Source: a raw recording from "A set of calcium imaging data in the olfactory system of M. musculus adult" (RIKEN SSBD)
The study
In vivo two-photon GCaMP imaging at several levels of the adult mouse olfactory system, comparing activity during nasal airflow (natural breathing, artificial sniffing or continuous flow) and during odors at several dilutions.

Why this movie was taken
It is one trial of a concentration series (other trials: acetophenone and guaiacol dilutions). The file name suggests a blank, with no odor. The mouse is alive, tracheotomized and artificially sniffed, one cycle per 0.6 s (inferred). GCaMP3 reports calcium in mitral/tufted cells, probably dendrites in glomeruli (inferred). Both panels show the same 493 x 24 µm strip, 0.66 µm per displayed pixel. Top: fluorescence in gray, fixed contrast. Bottom: dF/F against the mean of 48-53 s; black no change, red +30%, yellow +80%, white +150% or more, blue -25%, cyan -50%. The 208 frames, each the mean of 3 scans, are 0.105 s apart and cover 48.0-69.8 s of a 73 s recording. Stimulus times are not recorded; odor onset in the odor trials is inferred at about 55 s. No breathing trace, motion correction or bleaching correction, so movement or focus shifts can appear as dF/F changes; dF/F is blurred by 4 µm.

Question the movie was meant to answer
Does mitral/tufted fluorescence change during a trial without odor, and if so when, where and with what rhythm?

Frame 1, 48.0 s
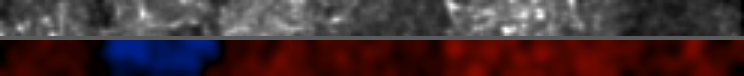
The strip probably crosses several glomeruli of the olfactory bulb, where sensory axons expressing the same odorant receptor converge on the apical dendritic tufts of mitral and tufted cells. Receptor input depolarizes the tufts, calcium enters, and GCaMP3 brightens; periglomerular and short-axon cells shape that excitation. Other work shows that many olfactory sensory neurons also respond to airflow pressure (reviewed in PMC8007577), so sniffing clean air can drive some glomeruli. With tracheotomy, nasal airflow is separated from the animal's own breathing, and this apparent blank trial tests whether airflow or ongoing network activity alone moves mitral/tufted calcium, and whether it follows the 0.6 s cycle.

The tufts are already in unequal states. One compartment about 75 µm wide, the size of a glomerulus, sits roughly 10% below its own 48–53 s average, while its neighbours are 5–10% above theirs, most clearly the brightly textured neuropil further along. Detector offset is included, so the true changes are probably larger. The low signal stops sharply at the compartment's borders, which suggests a shared calcium state among tufts of one glomerulus rather than a focus shift, which should spread across borders. Being below average means that this glomerulus must be higher at other times in the baseline window; whether it is in a sniff-cycle trough or a slower lull cannot be told from one frame.

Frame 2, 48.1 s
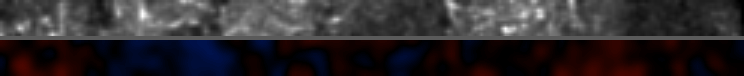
The glomeruli are converging on their baseline calcium from opposite sides. In about 0.1 s the low compartment recovers from roughly 9% below its average to about 3–4% below, while most neighbours lose their 6–11% excess and fall to near zero. Near-end tufts and those just before the far end keep about 3–5% of theirs. Laser drift or bleaching would push every glomerulus the same way, so opposite changes favour local differences in activity. The bright neuropil dims without moving sideways, which argues against lateral slip, though a small axial shift could still contribute to the widespread fall.

Probably calcium is being cleared from the neighbours' tufts after earlier input, while fresh receptor or network drive reaches the low glomerulus, putting it in a different phase of the sniff cycle. GCaMP3 decays over a few hundred milliseconds, so a drop of this size is plausible. Two frames cannot establish a rhythm; a return to the opposite pattern about 0.6 s after the first frame would support sniff locking.

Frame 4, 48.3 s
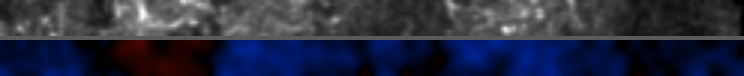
The glomeruli have swapped states: tufts in the formerly low compartment now hold roughly 4% more calcium signal than their average, while tufts in most neighbouring compartments have fallen about 4–10% below theirs. They were therefore crossing baseline at 48.1 s, not settling there. Most of the swap happens by 48.2 s; the tufts at the near end of the strip fall a frame later, and parts of the far end stay close to baseline.

Reversal within about 0.3 s, half the inferred sniff cycle, fits airflow-driven activity with this glomerulus roughly in antiphase to its neighbours. Receptor axons probably excite its tufts as the neighbours' calcium clears, with periglomerular inhibition perhaps sharpening the contrast. Receptor classes differing in pressure sensitivity or response delay could set the phases. The neighbours lose about 15% of their average signal in 0.2 s. GCaMP3 can follow this, with a decay of about 0.2 s in beating heart cells (PMC4630588), if a good share of the resting signal is itself activity-dependent; otherwise axial movement must add to it. A return to the starting pattern near 48.6 s would test the rhythm.

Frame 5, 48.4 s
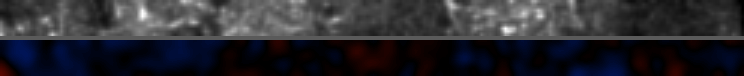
The glomeruli are swapping back. In about 0.1 s the tufts that had just peaked lose their excess and fall to roughly 3% below their average, while the compartments just beyond them climb from 4–10% below average to baseline or slightly above. Recovery is uneven: tufts at the near end of the strip are still about 4% low and those in the bright neuropil about 2% low, so the neighbours are not one synchronized group.

This is the direction expected on the way to the starting pattern near 48.6 s, and probably reflects the next airflow-driven receptor input reaching the neighbours as calcium leaves the first glomerulus. Its fall, about 7% of its average signal in one frame, is modest enough for GCaMP3. From this cycle alone, movement remains possible: a small axial shift from the animal's breathing or pulse could brighten one compartment and dim another if their structure differs with depth. Sniff locking is still unproven.

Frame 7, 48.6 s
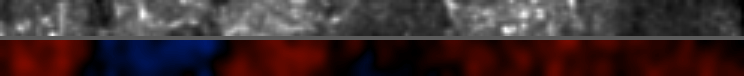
The glomeruli have returned to their opening pattern, completing one cycle in about 0.6 s as predicted. Tufts in the roughly 75 µm glomerulus are again about 6% below their average, while most tufts on both sides have risen to about 5–10% above theirs. Most of the exchange happens by 48.5 s; the near-end tufts and the compartment just beyond the low glomerulus then brighten further, while the dim compartment after it slips back to baseline, so the neighbours still differ in timing.

The match to the sniff interval strengthens the case for airflow-driven input, probably with receptor axons exciting the neighbours' tufts while the low glomerulus is between bouts of input or inhibited. The low glomerulus has lost only about 10% of its average signal in 0.2 s, within reach of GCaMP3. Rhythmic axial movement could repeat similarly, but acetophenone trials of the same strip argue against it as the main cause: glomeruli silenced after the odor lose this rhythm almost completely, while the antiphase glomerulus goes on cycling beside them. Tissue movement should have continued in all of them, so most of the rhythm is probably calcium.

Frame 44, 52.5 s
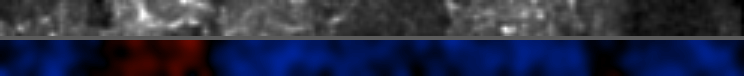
The glomeruli are still cycling in antiphase, with no lasting shift in calcium in most of them. After about seven cycles, tufts in the 75 µm glomerulus are again about 5% above their average while most neighbours are 6–11% below. This state matches 51.9 s, and lies about seven 0.6 s periods from the similar state at 48.3 s, so the rhythm has held its timing.

The latest cycle shows order among the neighbours. Compartments just beyond the antiphase glomerulus rise first, and tufts in the bright neuropil and near end peak about 0.1 s later. Receptor classes probably differ in airflow sensitivity or delay, with local inhibition shaping when each glomerulus is released. Mitral and tufted cells also prefer different phases of an odor-free sniff in other work (PMC7378796), so cell mix could contribute. One rigid focus shift would not easily stagger the glomeruli.

Amplitudes vary: near-end and bright-neuropil tufts reach nearly 15% above average, while far-end tufts barely exceed baseline, unlike at 48.6 s. The antiphase glomerulus keeps its depth, dipping about 7% as before. Weaker drive or slow focus drift could explain the far end; one cycle cannot show a trend.

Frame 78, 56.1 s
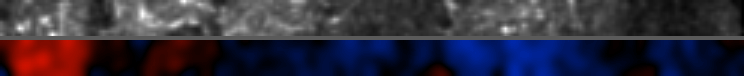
Tufts in the near-end glomerulus, about 60 µm wide within the strip, have added a large calcium transient to the ongoing rhythm. They start near baseline at 55.6 s, reach about 25% above it within a frame, peak near 50% at 55.8 s (60% in the brightest tufts) and still hold about 20% at 56.1 s, a phase when they were 7% below average at 52.5 s. The rise stops at the glomerular border, landmarks stay put, and the decay over several frames suits GCaMP3. This is real excitation rather than a focus shift.

The compartment just beyond the antiphase glomerulus rises to about 16%, slightly more than its usual 10%, and soon falls below baseline. The others, including the antiphase glomerulus, still keep the 0.6 s cycle.

The timing fits the inferred odor period, and selective recruitment suggests that particular receptor axons were driven during one sniff. In acetophenone trials of this strip, even at 1:2700, the compartment beyond and the bright neuropil rise above 100% from about 55.0 s; neither does here, so this is no ordinary acetophenone trial. A guaiacol 1:2700 trial lowers the near end and drives the far end instead. Odor traces too weak for the other glomeruli, or a valve-related airflow change, could be the cause; repetition on later sniffs would separate sustained drive from a single transient.

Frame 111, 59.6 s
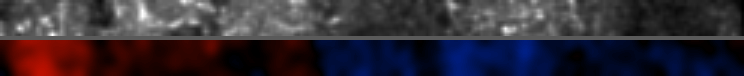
The near-end glomerulus is still being driven about 3.5 s after its first large response, in step with the 0.6 s rhythm. Its tufts have pulsed on every cycle: a second pulse near 47% at 56.4 s, then smaller ones near 30%. In the latest they climb from a few percent above baseline at 59.2 s to about 27–30% at 59.4–59.5 s, then drop to about 16% by 59.6 s. This is sustained, sniff-gated receptor input rather than a single transient, as lingering odor or a changed airflow could produce. The fall after two pulses may reflect receptor adaptation or inhibition.

The response stays selective: the compartment beyond the antiphase glomerulus reaches about 18%. Far-end tufts rise briefly to 12–14% at 56.4 and 58.2 s. Bright-neuropil tufts swing only from about 12% below baseline to 2–3% above. Their structure is unchanged, so inhibition is more likely than focus drift, and their low range began within a second of the near-end response.

The decay remains compatible with GCaMP3. In acetophenone trials these same tufts can fall about 40% below their resting average, so baseline here is already an active state and each drop between sniffs is only partial clearance.

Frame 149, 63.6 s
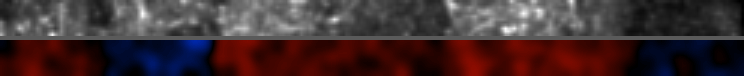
The near-end glomerulus has lost its added response, while the 0.6 s rhythm continues. It pulsed four more times, to about 25–30%, with the troughs reaching baseline by 61 s; the last pulse came at 61.8 s and the next, at 62.4 s, reached only 3%. Its tufts now swing from about 9% above baseline at 63.0 s to 6% below at 63.3–63.4 s and back by 63.6 s. The extra excitation was therefore separable from the cycling and stopped between two sniffs, which suits clearance of odor or altered airflow better than slow receptor adaptation.

Far-end tufts added one transient of their own, about 20% at 61.8 s, several times their usual peak, and were near baseline again 0.3 s later. It coincides with the last near-end pulse. In a guaiacol trial the same tufts also have their largest pulse at about the end of the odor, so a stimulus-offset event is possible.

The bright neuropil has regained a full swing, from about 9% below baseline to 12% above, from 62.3 s, as the near-end response stopped. With its structure unchanged, release from inhibition recruited by the driven glomerulus is the likelier explanation; bleaching would not recover.

The antiphase glomerulus still opposes its neighbours, and the dim compartment still rises first, which fits lasting airflow drive.

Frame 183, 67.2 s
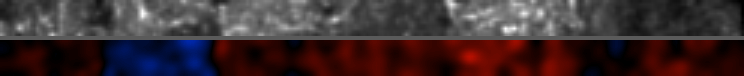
The glomeruli are back to airflow-like cycling with no added near-end response. Near-end tufts swing from about 9% below baseline to 5% above, close to their range before the response. The compartment just beyond the antiphase glomerulus has dropped as a whole: its peaks were still 11–12% at 64.2–64.7 s, about their original level, but from 65 s they reach only 1–6%, and its troughs deepen to about 13% below baseline. Any added drive had therefore already gone, and the later fall shifts the whole range without shrinking the swing. Fine structure begins to change slowly over the same seconds, so a small depth drift is the likelier cause. Far-end tufts, slightly below average at 63.6 s, now rise with most neighbours.

The antiphase glomerulus peaks near 66.9 s, about 31 periods of 0.6 s after its 48.3 s peak. Such steady timing suits a machine-set sniff better than free breathing. At 67.1 s near-end and antiphase tufts are both low while farther compartments have recovered, so at least two delays exist. Differing receptor input and local inhibition could produce these.

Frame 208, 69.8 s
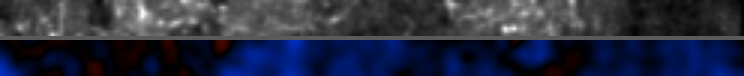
The glomeruli finish the movie still cycling with airflow-like timing, and no further large near-end response appears. Most farther tufts are about 4–11% below baseline as the latest calcium wave subsides, while near-end and antiphase tufts are close to theirs. In that cycle, tufts in the dim compartment and bright neuropil rose first, while near-end tufts followed about 0.1 s later and stayed high longer. The antiphase glomerulus peaked at 69.3 s, 35 periods of 0.6 s after its 48.3 s peak, so the clock never slipped, and its excess, about 4%, matches that first peak.

The compartment just beyond the antiphase glomerulus now swings from roughly 15% below baseline to barely above it. Its swing is nearly as wide as at the start, so the drive persists while its base level has sunk. Slow depth drift is the likeliest reason, because the fine structure of the strip, most of all the bright neuropil, has gradually changed as the tissue crept by about 0.1 µm; inhibition could add to it. Far-end tufts also barely reach baseline. Near-end and bright-neuropil tufts still peak 4–15% above theirs, which argues against uniform bleaching. The rhythm thus outlasts the selective near-end response, and lateral movement within each cycle is far too small to produce it.

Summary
In the olfactory bulb, sensory axons expressing the same receptor converge on one glomerulus and excite mitral/tufted dendrites there, while local interneurons shape the response. From 48.0 s, mitral/tufted GCaMP3 signal rose and fell every 0.6 s, usually by 5–10% either way (more if detector offset were removed). One 75 µm glomerulus ran nearly in antiphase to its neighbours: low at 48.0 and 48.6 s, high at 48.3 and 52.5 s. The rhythm stayed in time to 69.3 s, which suits a machine-set sniff.

From about 55.7 s the near-end glomerulus added a strong response of eleven pulses, one per cycle. The first two averaged about 50% (60% in the brightest tufts); later ones fell to 25–33%, probably through receptor adaptation or inhibition. Between later pulses the signal fell almost to baseline. The response stopped abruptly after the pulse at 61.8 s. The compartment beyond the antiphase glomerulus rose only slightly above its usual range. Far-end tufts gave small transients at 56.4 and 58.2 s and one of about 20% at 61.8 s. Cycling then continued to the end, with slow depth drift probably lowering some compartments after 65 s.

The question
Yes, in two main ways, though the cause of the second is open. A 0.6 s rhythm occupies nearly the whole strip throughout, with glomerulus-specific phase (48.0, 48.3, 48.6, 52.5, 63.6 s). It is probably mostly calcium: lateral movement within the cycle is negligible, and in acetophenone trials of the same strip it almost vanishes from glomeruli silenced after the odor while the antiphase glomerulus keeps cycling. Odor-free sniff locking is also known from other work (PMC7378796, PMC5179112). A selective near-end response, pulsing at the same interval, lasts from about 55.7 to 62.0 s. It is real excitation, because it is large, confined to a glomerulus and separable from the continuing rhythm. With no breathing or valve trace, locking to the sniff is inferred. Nor can I confirm that the trial was odor-free.

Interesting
1. The near-end response spans about the same period as the odor responses in other trials, yet it resembles neither odor: acetophenone at 1:2700 drives the compartment beyond and the bright neuropil above 100%, and guaiacol at 1:2700 drives the far end. The near-end rhythm before the response was also only about half as large as in four odor trials, so this glomerulus was already in a different state. A trace of odor, a mislabelled trial or valve-altered airflow could cause the response. I am confident of the response, not its cause. Repeat with clean tubing and a photoionization detector, and test this glomerulus at much higher dilutions.

2. One glomerulus opposes its neighbours, lagging the bright neuropil by about 0.27 s, and the dim compartment leads it by about 0.04 s. Both relations recur in the odor trials' baselines. Near-end tufts lag by about 0.05 s here but lead slightly in the others. Receptor-specific airflow delays or interglomerular inhibition could set these phases. Confidence is high for the pattern, fairly good for a neural origin, low for the mechanism. Change or stop the sniff, image a calcium-insensitive red marker at the same time, and block receptor input.

3. Bright-neuropil peaks fell from about 10% to 4% during the near-end response and returned to 12% within a cycle of its end. The fine structure did not change meanwhile, so focus drift is unlikely, and lateral inhibition recruited by the driven glomerulus is a fair guess. Confidence is moderate, because one trial shows it once. Check repeated trials with axial tracking, then silence short-axon cells.

